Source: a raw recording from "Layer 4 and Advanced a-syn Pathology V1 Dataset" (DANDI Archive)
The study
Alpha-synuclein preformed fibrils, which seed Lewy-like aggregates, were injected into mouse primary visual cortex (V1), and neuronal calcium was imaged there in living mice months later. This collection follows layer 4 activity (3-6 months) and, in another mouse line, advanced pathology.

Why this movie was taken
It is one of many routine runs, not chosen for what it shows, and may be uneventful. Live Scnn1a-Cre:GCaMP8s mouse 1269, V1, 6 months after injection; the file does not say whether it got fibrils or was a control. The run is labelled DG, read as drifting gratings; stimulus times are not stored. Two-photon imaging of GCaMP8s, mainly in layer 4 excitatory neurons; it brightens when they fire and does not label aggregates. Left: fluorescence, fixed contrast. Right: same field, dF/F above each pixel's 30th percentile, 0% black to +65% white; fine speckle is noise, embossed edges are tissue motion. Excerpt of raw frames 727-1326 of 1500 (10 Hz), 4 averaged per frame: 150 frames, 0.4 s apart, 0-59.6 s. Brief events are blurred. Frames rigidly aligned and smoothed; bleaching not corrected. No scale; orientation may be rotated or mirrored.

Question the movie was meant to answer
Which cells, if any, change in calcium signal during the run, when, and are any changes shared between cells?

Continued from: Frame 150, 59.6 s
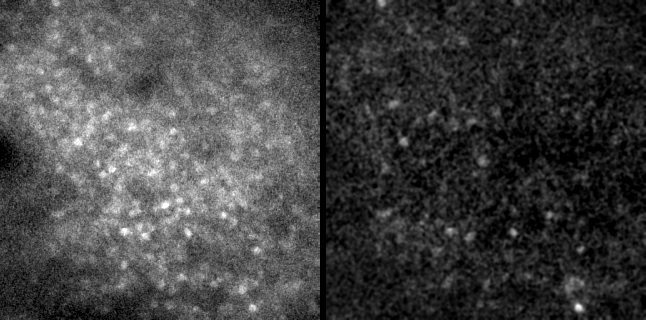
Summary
Layer 4 excitatory neurons receive thalamic visual input, excite one another and signal chiefly to layer 2/3. Their firing admits calcium, brightening GCaMP8s until it is cleared. Here, activity stayed sparse and changed membership continually. One outlying neuron was saturated to 4.8 s while others joined it in loose sequence; it faded by 8 s and returned at 13.2-19 s and 36-39 s. Scattered cells lit up together at 5.6 s, a small set at 8.8 s, and overlapping groups until 14.8 s. Two distant cells started together at 18.8 s, then diverged. A broader episode around 22-25.6 s ended in near-silence by 29.6 s, and single cells then took turns. Two waves came around 38.4 and 43.6 s, one central neuron dominated 44.8-52.4 s, and flank and corner neurons followed. The diffuse signal, probably neuropil plus out-of-focus cells, rose and collapsed repeatedly, by up to 15% within 0.4 s. The pattern of in-focus somata stayed the same across these swings, so focus shifts do not explain most of them; a change in collected light is not excluded.

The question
The movie answers this largely, except for cause. Individual changes are clear: the outlying neuron at 0-4.8 and 13.2-19 s, the outer neuron at 18.8-26 s, the isolated upper neuron at 28-33 s, the dominant central neuron at 44.8-52.4 s and the flank neuron at 55.2-57.6 s. Several stayed bright while the glow fell, supporting cell-specific calcium. Some changes are shared: four to six cells switched on within one 0.4 s step at 5.6, 10.0, 12.0, 24.4 and 54.0 s, and onsets clustered more than independently shifted traces would. Some distant cells shared more than one episode: the outlying and an upper central neuron (0-5 and 13-19 s), and a lower-edge and a corner neuron (about 10 and 25.6 s). Most groups then separated. Without stimulus times, a grating response cannot be told from spontaneous or arousal-related drive. Nothing here shows an effect of fibrils.

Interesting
1. A few neurons recur. The dominant central neuron was active on and off through the first 15 s, silent for about 17 s, then active from 32 to 53 s. It may be strongly tuned or unusually excitable. I am confident of the recurrence, not the cause. Logged stimuli and targeted electrical recording would test it.

2. Somatic activity often departs from the diffuse signal: the dominant cell fell before the 47.2 s swell and peaked at 52.0 s. In layer 2/3 of mouse V1, neuropil activity is much more coherent over distance than cell firing (PMC5519560), so the glow here may pool a shared input that individual cells largely filter out. My confidence is moderate. A calcium-insensitive reference fluorophore would separate calcium from collected light.

3. Some somata, including one lower central cell, look bright in raw fluorescence at 5.6, 19.2, 52.4 and 59.6 s with little dF/F. High indicator expression, raised resting calcium or steady firing hidden by the baseline could explain this. The pattern is moderately secure, its meaning uncertain. Lifetime calcium imaging with a suitable indicator, and post-mortem staining for aggregates, would distinguish these and test any link to pathology.

